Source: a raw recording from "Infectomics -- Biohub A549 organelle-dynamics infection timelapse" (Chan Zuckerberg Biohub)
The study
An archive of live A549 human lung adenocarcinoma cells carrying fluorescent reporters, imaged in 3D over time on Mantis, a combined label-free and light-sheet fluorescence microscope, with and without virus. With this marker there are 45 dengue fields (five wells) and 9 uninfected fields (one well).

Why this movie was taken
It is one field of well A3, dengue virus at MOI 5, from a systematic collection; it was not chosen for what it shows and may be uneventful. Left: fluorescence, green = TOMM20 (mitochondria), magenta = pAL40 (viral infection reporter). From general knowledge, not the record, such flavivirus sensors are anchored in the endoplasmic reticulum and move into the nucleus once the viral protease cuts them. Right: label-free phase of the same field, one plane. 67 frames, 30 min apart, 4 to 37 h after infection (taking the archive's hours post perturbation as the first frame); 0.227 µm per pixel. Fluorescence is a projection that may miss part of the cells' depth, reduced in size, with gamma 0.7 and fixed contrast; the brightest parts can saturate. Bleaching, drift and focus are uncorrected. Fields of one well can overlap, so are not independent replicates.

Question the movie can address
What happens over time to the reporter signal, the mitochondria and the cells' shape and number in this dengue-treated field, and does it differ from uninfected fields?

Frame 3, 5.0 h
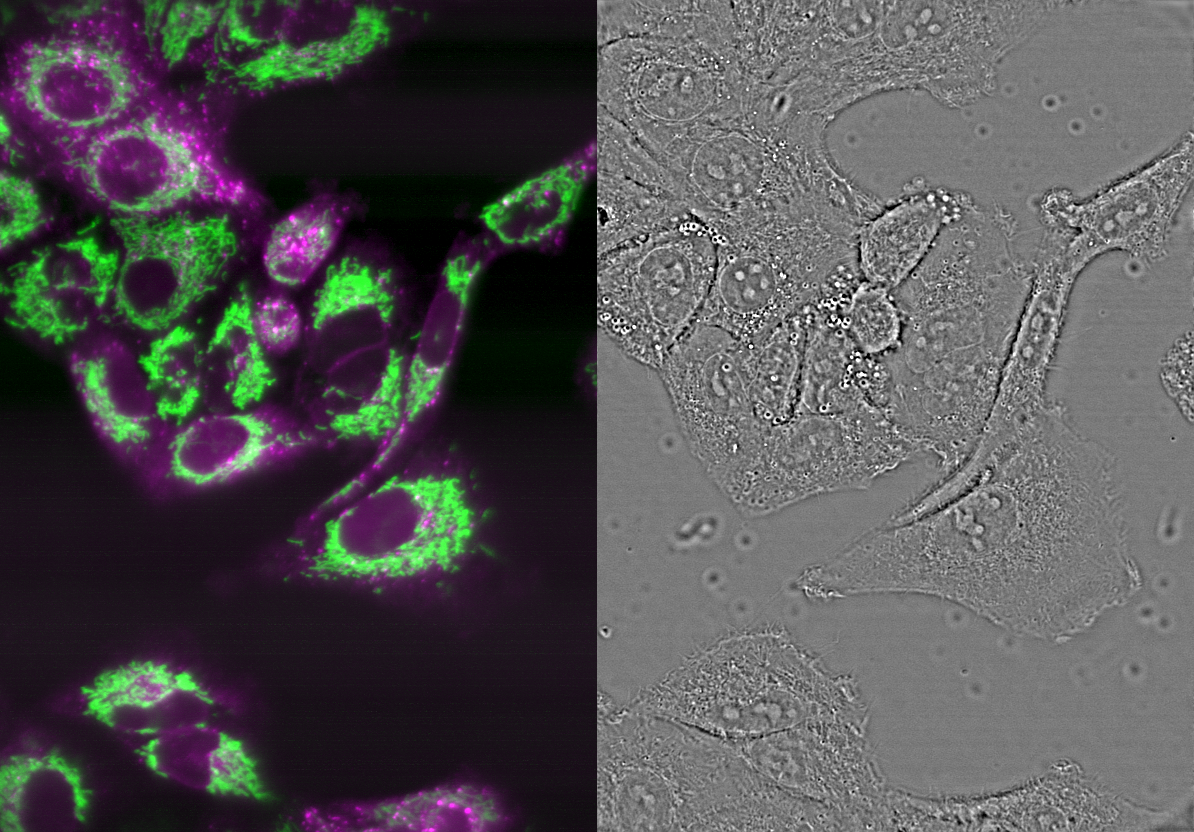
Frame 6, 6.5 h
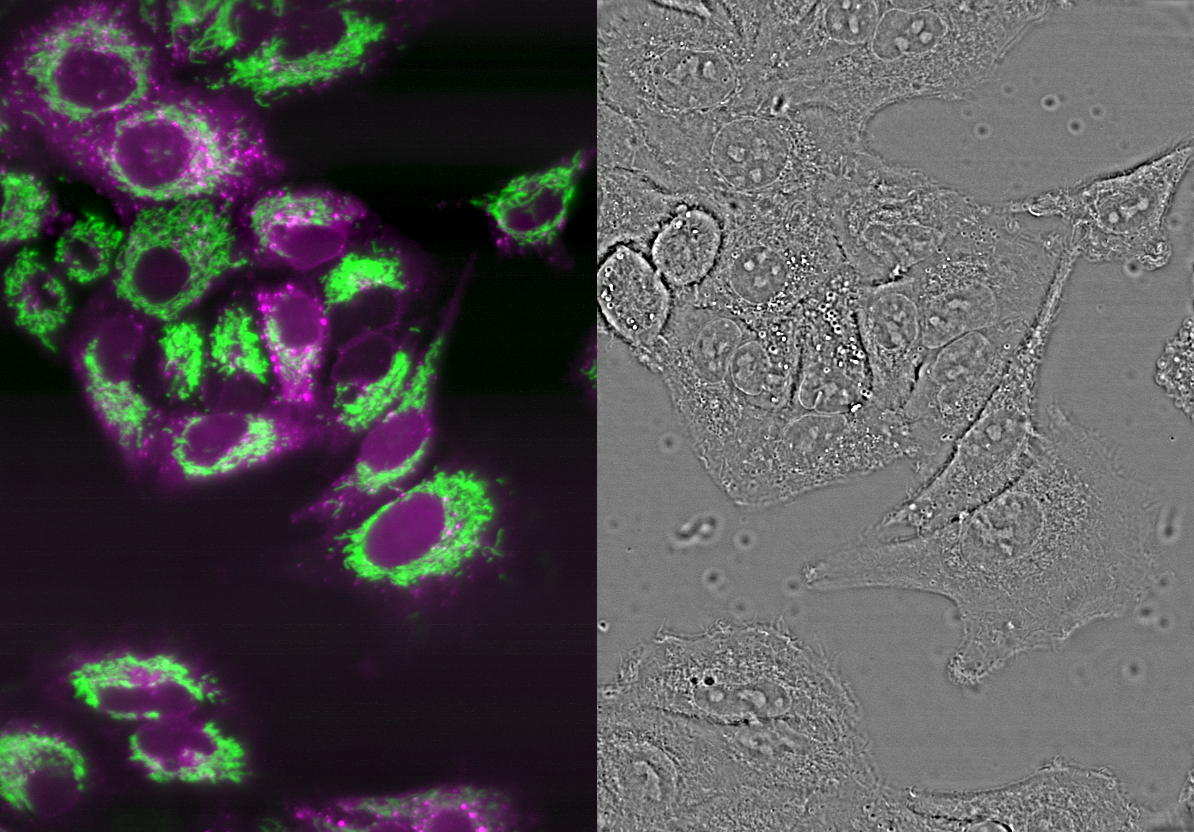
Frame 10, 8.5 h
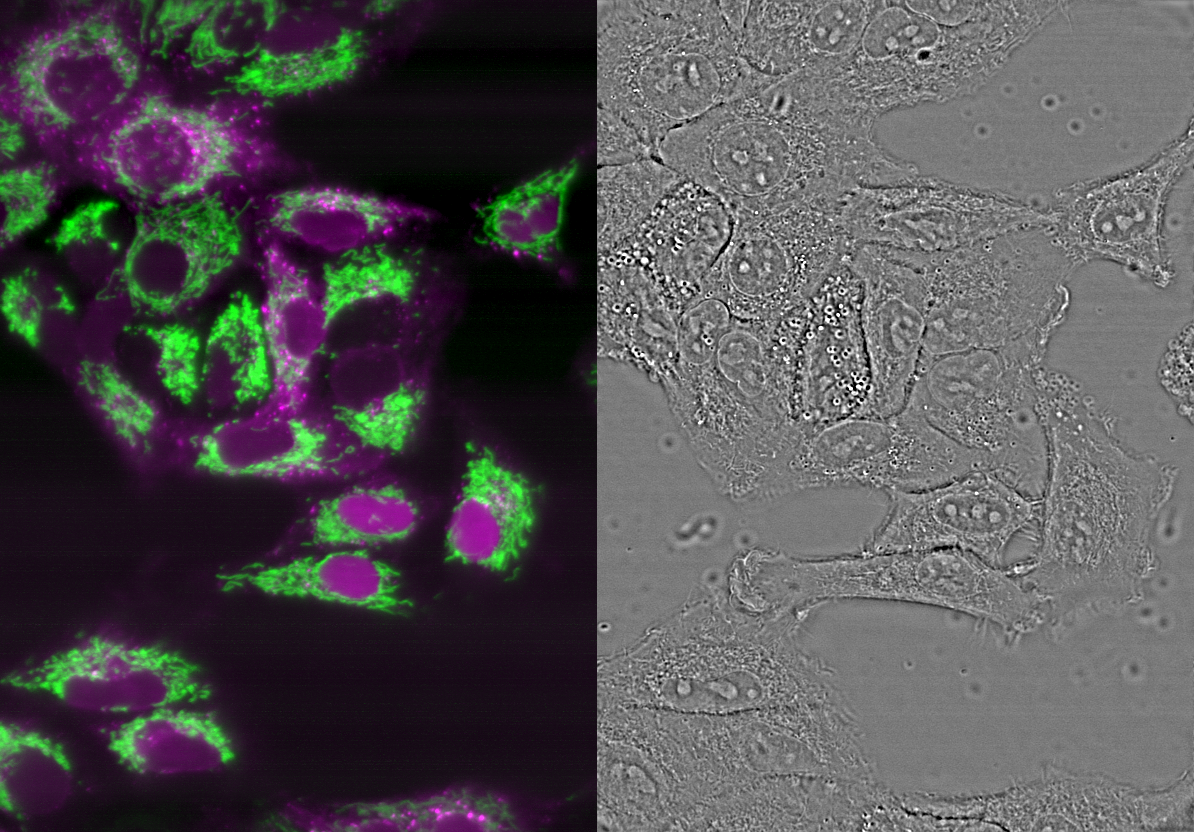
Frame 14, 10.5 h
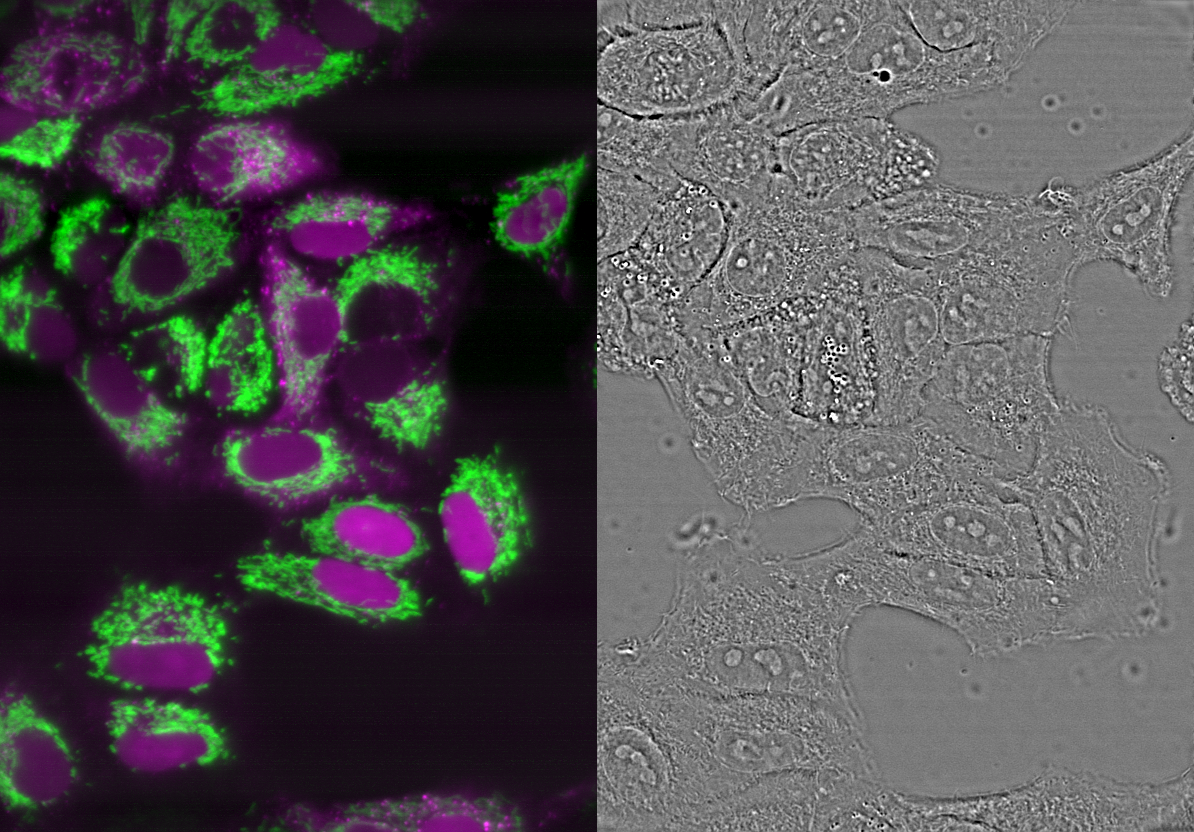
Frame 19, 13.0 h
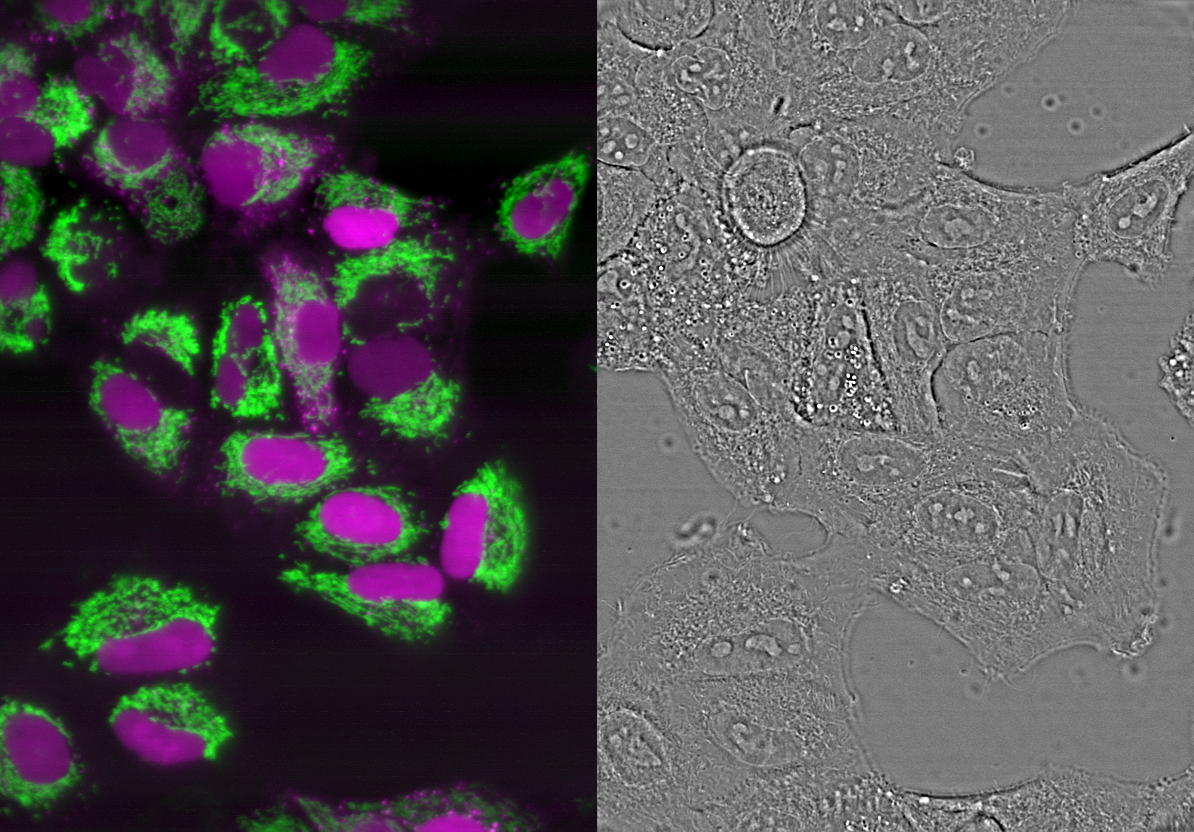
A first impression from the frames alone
Sister cells differ in sensor-release time, and the sister that filled first never divides again. Seen: the upper-right daughter fills its nucleus by about 12-13 h and keeps one intense nucleus to 37 h without visible division. The slender daughter fills about two hours later (13-15.5 h) and divides at about 22 h, roughly 17 h after birth. The two bodies at 5.0 h were unequal in size. Known: sisters share cytoplasm and often have correlated cycle lengths. Inference: unequal inheritance of virus, ER or sensor, or separate entry events, could shift protease onset, and earlier onset might block the next cycle. This is one pair, so chance is a strong alternative.

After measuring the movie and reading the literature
Sister cells differ in sensor timing and division
In one pair of daughter cells in a dengue-treated field, the infection sensor switched on 2–3.5 hours earlier in one, which did not divide again while its sister did; this is a single pair, sensor-positive cells can still divide and uninfected sisters also differ, so a link between early sensing and no division is not shown.

The tests that would settle the proposed link, many sister pairs with fill times and a cycle marker, were not run; the second does not exist in these data. What follows rests on one focal pair and a few comparisons.

An A549 mother in a dengue-treated field leaves two daughters at 5.0 h. In the upper one the nuclear sensor climbs from about 8.5 h and is half-maximal near 11.5 h; in the slender one it is flat to 12.5 h and half-maximal near 13.5 h. The lag is 2-3.5 h depending on the measure, before display saturation. The slender sister divides at 22 h; the upper keeps a single nucleus to 37 h. The reader's description is right, in 1 of 1 pair.

The explanation is not supported. The size difference at birth lasts one frame and is what a projection that misses part of the depth, or unfinished spreading, would give. The projection could not plausibly produce the lag, a several-fold nuclear rise, nor the division, which phase shows independently.

Sensor release does not stop mitosis at every stage: four measured positive cells in three dengue fields divided, including the slender sister and a neighbour positive before the upper daughter. Two of the four turned positive only 1-3 h before mitosis, so they say little about an earlier block. Uninfected sisters also differ: in one of two pairs followed, one cell divided about 25 h after birth and the other did not within 29.5 h; in the second, neither divided in 32.5 h.

Some counts lean the other way. Of seven daughters that filled within about 6.5 h of birth or were born positive, none was seen to redivide (the upper daughter; four in A4; two in B4), while the slender sister, filling about 8.5 h after birth, did. The B4 two apparently died before the end, and the A4 four were zoomed only to frame 30. Against 1 of 4 uninfected daughters this is no difference, but it leaves an early-cycle effect open. Also, the two A4 pairs filled 0 and about 1 h apart, so the focal lag may be unusually large.

Best reading, about 65%: two ordinary variations meeting in one pair. An early-cycle effect of infection is given about 12%. Seen: lineage, lag, divisions. Untested: cause of the lag, cause of non-division, and that nuclear filling reports viral protease here (general knowledge). The nearest paper opened, PMC9640912, already times this kind of sensor per cell; PMC11876327 covers quiescence in A549. Only a single-pair lineage example is left as new.

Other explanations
Onset before some early-cycle point lowers the chance of the next division: about 12%. For: 0 of 7 early-filled daughters redivided, S (later fill) did. Against: expected rarely in uninfected too (1 of 4); small, biased sample. A block at any cycle stage is ruled out by the 4 measured dividing positive cells.

Reverse cause (cycle position or exit alters sensor release): about 8%. No cycle marker; untested.

Unequal inheritance of virus, ER or sensor: about 25% for the lag alone, not exclusive of the best explanation. Against: size and sensor inequality vanishes in one frame, and S then has about 26% more thresholded sensor. Virus is not visible.

More substrate in S delays its visible fill: about 20% for the lag alone. S has brighter perinuclear sensor (0.30-0.46 vs 0.12-0.36 at 5.5-12.5 h), but its absolute nuclear rise is later too.

Tracking, focus, projection or saturation: under 3% for lag and division; likely for the birth-size difference.

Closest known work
Nearest opened: PMC9640912 (passages read): protease-released NLS reporter for dengue in live U2OS cells; time of 50% nuclear signal for 23 infected cells, none in mock. Same: sensor principle, per-cell timing. Differs: U2OS; no lineage analysis in the passages returned. The Fig. 7D caption says onset times per cell are plotted; figure not viewed.

PMC11876327 (passages read): A549 and other lung lines with cycle reporters; p21-dependent quiescence inherited by daughters. Same: cell line, non-dividing cells without virus. Differs: no virus.

PMC8100109 (one passage read): poliovirus single cells; start and midpoint times seem set by cellular factors. Differs: virus; no sister passage returned.

PMC8703172, PMC5364389, PMC6418128 (openings only): proliferation-quiescence heterogeneity; sister transcription correlation. Not infection.

Left as new: only a one-pair example of flavivirus-sensor onset in sisters with their next division, not found in print in a shallow, openly licensed search.

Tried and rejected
Unequal birth size as cause: lost in one frame. Missed division of U: one nucleus throughout. Block at any stage: contradicted by 4 measured dividing positive cells.
Tests the claim needs and that were not run (call budget spent): fill time, birth time and division across many sister pairs; division rate in positive versus uninfected cells of equal age; any cycle marker (none in the data). Other main-movie neighbours with differing division (apposed pair, about 16 vs 23 h; lower-left pair, about 19.5-20 h vs none) were born before the movie, so sisterhood is only inferred and they are not counted. Crowded lineages in A2_002002 were not resolved.

